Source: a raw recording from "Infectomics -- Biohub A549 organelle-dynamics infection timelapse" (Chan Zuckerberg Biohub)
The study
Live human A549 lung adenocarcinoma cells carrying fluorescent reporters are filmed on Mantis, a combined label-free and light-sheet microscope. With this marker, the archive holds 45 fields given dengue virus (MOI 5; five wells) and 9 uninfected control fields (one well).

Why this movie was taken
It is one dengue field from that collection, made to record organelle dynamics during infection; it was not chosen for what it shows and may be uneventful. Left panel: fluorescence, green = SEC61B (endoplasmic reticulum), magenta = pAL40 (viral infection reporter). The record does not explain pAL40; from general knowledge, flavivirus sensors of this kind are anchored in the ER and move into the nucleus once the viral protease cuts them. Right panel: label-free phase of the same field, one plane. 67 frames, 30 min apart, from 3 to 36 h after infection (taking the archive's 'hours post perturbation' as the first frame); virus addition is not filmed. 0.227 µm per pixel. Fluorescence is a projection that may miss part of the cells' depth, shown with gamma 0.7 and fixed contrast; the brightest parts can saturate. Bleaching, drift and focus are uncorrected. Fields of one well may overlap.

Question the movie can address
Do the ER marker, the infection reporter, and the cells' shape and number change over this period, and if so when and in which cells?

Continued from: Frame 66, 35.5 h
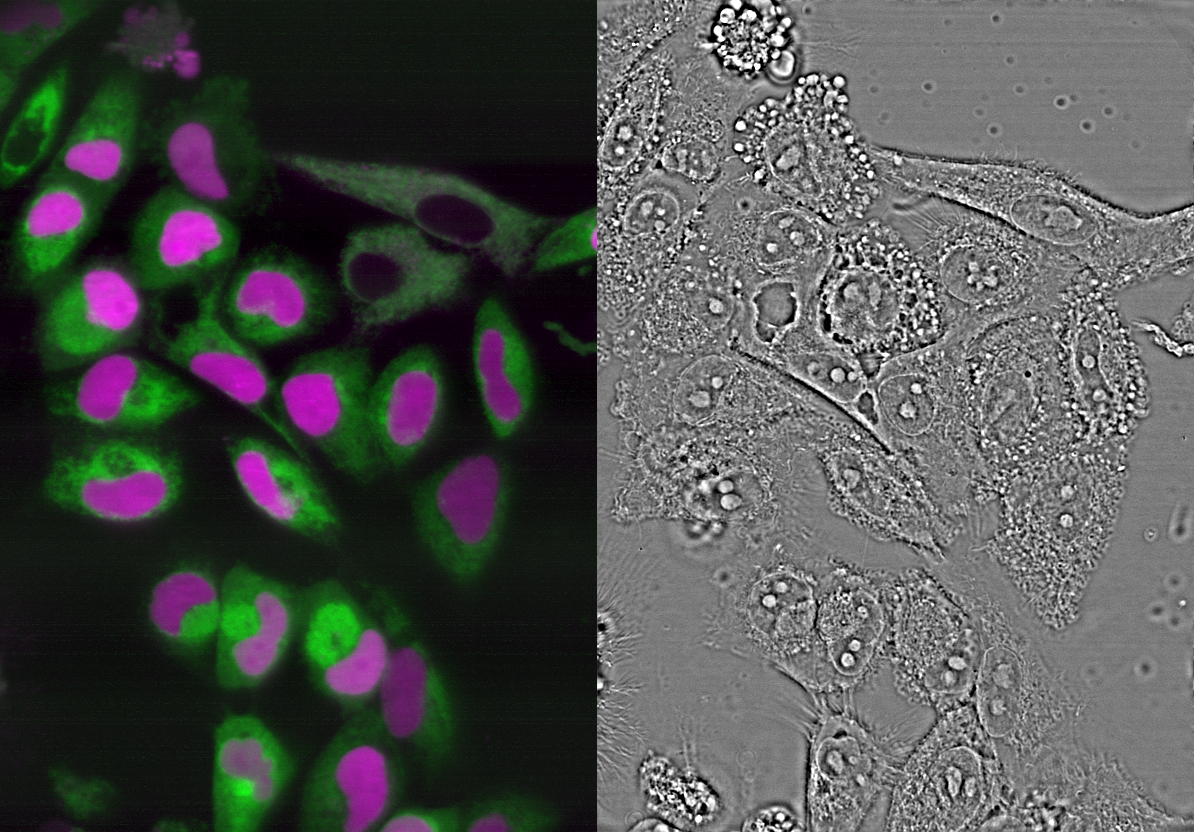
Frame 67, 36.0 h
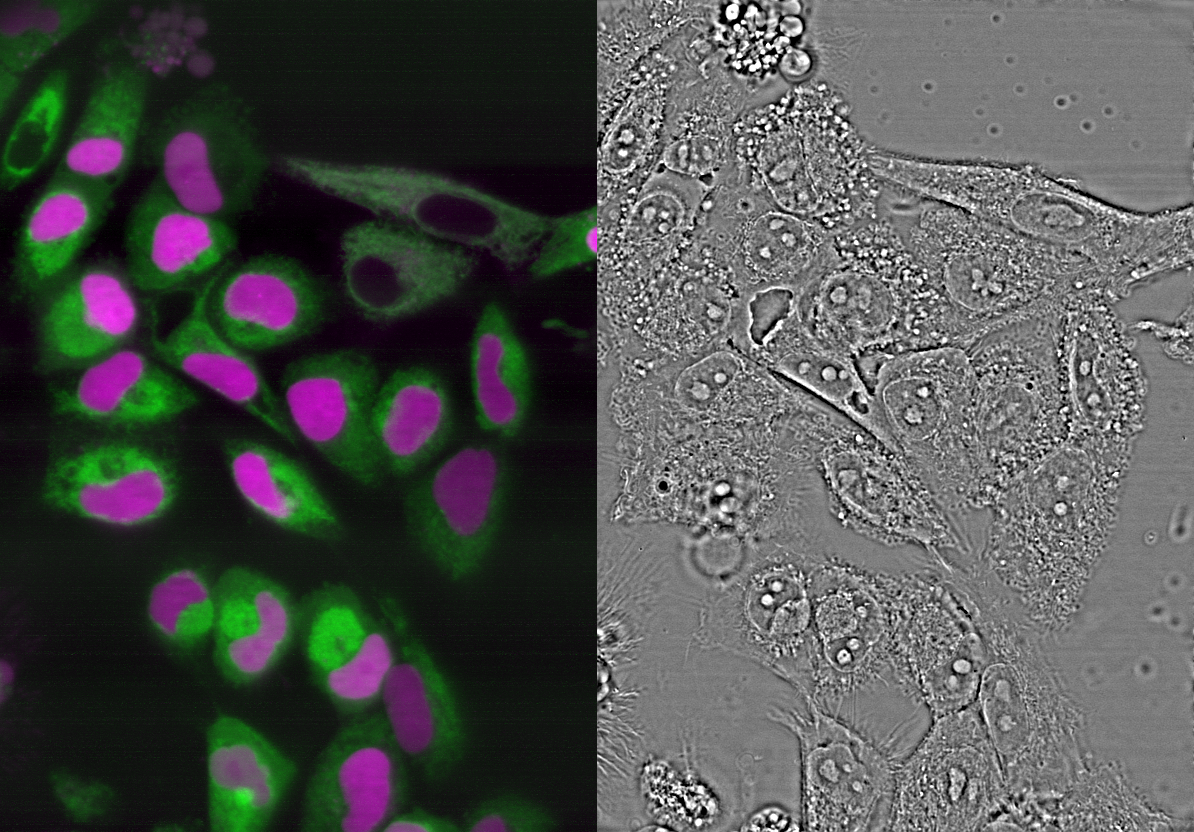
The recording closes with another vacuolated cell recovering. The central island cell loses most of its vacuole ring within 30 min, and its nuclear notch becomes shallower while pAL40 stays nuclear. The vacuoles probably pressed on the nucleus, though compact SEC61B still fills the remaining notch. The neighbour below the top corpse has fewer rounded bodies at its margin and an intact nucleus, so its retraction has not led to death so far. The corpse's own pAL40 fades sharply, probably as its membranes leak.

Both outer-edge nuclei and the SEC61B-rich upper left cell's nucleus remain dark. Over the series, sensor activation spread early and unevenly, followed by clumped ER, continued divisions, largely reversible vacuolation and scattered apoptosis-like deaths, two of them in cells that had vacuolated hours before. Two uninfected fields help sort these: over the same 36 h their cells divide and some have notched or lobed nuclei, but they show no nuclear pAL40 build-up, ER clumping, vacuole rings or blebbed corpses. Infection therefore probably drives the latter group, while nuclear shape alone says little. All uninfected fields share one well, and nothing here stains virus, so the link in each single cell remains inferred.

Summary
Dengue translates and replicates on ER membrane, where its protease NS2B-NS3 cuts the viral polyprotein. If pAL40 is an ER-tethered protease sensor, cutting frees it to enter nuclei. At 3 h most nuclei excluded pAL40 and SEC61B formed a fine mesh. One nucleus began to fill by 4.5-5 h, many by 10.5 h and laggards by 16 h, while some cytoplasms lost signal. Two uninfected fields kept dark nuclei for 36 h. Two sisters born at 8 h, and an SEC61B-rich cell with little pAL40, also kept dark nuclei here.

Sensor-positive cells divided until at least 29.5 h, and their daughters' nuclei usually refilled within about 30 min, as expected of already cleaved reporter. SEC61B clumped beside nuclei from about 12-13.5 h and most strongly near 19.5 h. Bent or lobed nuclei accompanied it, but some notches came before sensor activation and uninfected cells show them too. Vacuoles, present in one cell from 3 h, became widespread after 25 h and often cleared. Apoptosis-like deaths began at 18.5 h and recurred from 27 h.

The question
Largely answered for the field, not for each cell. pAL40 moves from cytoplasm to nucleus in most cells between about 5 and 16 h (compare 3 and 14.5 h), sparing the outer-edge sisters; it does not in two uninfected fields, even after division. Local SEC61B clumping rises by about a quarter from 6-9 h to 19.5 h, similarly in dengue field B4, but stays flat in the uninfected fields. Nuclear lobing is not infection-specific. Vacuole rings and blebbed corpses were seen in both dengue fields but not in the two uninfected ones. Nuclei in view rise from about 18 at 3 h to about 29 at 24.5 h, then fall to about 25 at 36 h as deaths (18.5, 27-27.5, 32.5 and 34.5-35 h) and exits outweigh division. The uninfected fields share one well and infection is not stained, so viral staining and more control wells are still needed.

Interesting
1. Dense SEC61B gathers on one side of the nucleus, sometimes around a dim centre, and re-forms within about an hour of division. It may be a viral replication compartment, but its route is disputed: Zika compartments converged on the nucleus without microtubules (PMC10754076), whereas in A549 cells West Nile and Zika replication sites clustered at the microtubule-organizing centre and needed microtubules (PMC13288479). The clumping is clear, its nature uncertain. Test with centrosome, dsRNA and NS3 labels and microtubule depolymerisation.

2. Extreme vacuolation reverses, yet may not be harmless. One lower-group cell forms a SEC61B-lined honeycomb at 28.5 h and recovers by 33 h. But the cells that died at 32.5 and 35 h had vacuolated at 23.5-24 h and 26.5-29 h, then cleared. Vacuolation may mark stress that kills later, or be common and unrelated. The histories are clear, the link rests on two cells. Test by tracking many vacuolated and unvacuolated cells to death, with dextran uptake and ER-lumen markers.

3. Both outer-edge sisters exclude pAL40 for 28 h after birth beside positive cells, looking like uninfected cells. Their mother may have escaped infection, or they share a protective state or faulty sensor. Confidence is low with one pair. Test by lineage tracking many families, then staining viral RNA, NS3 and interferon-response proteins.

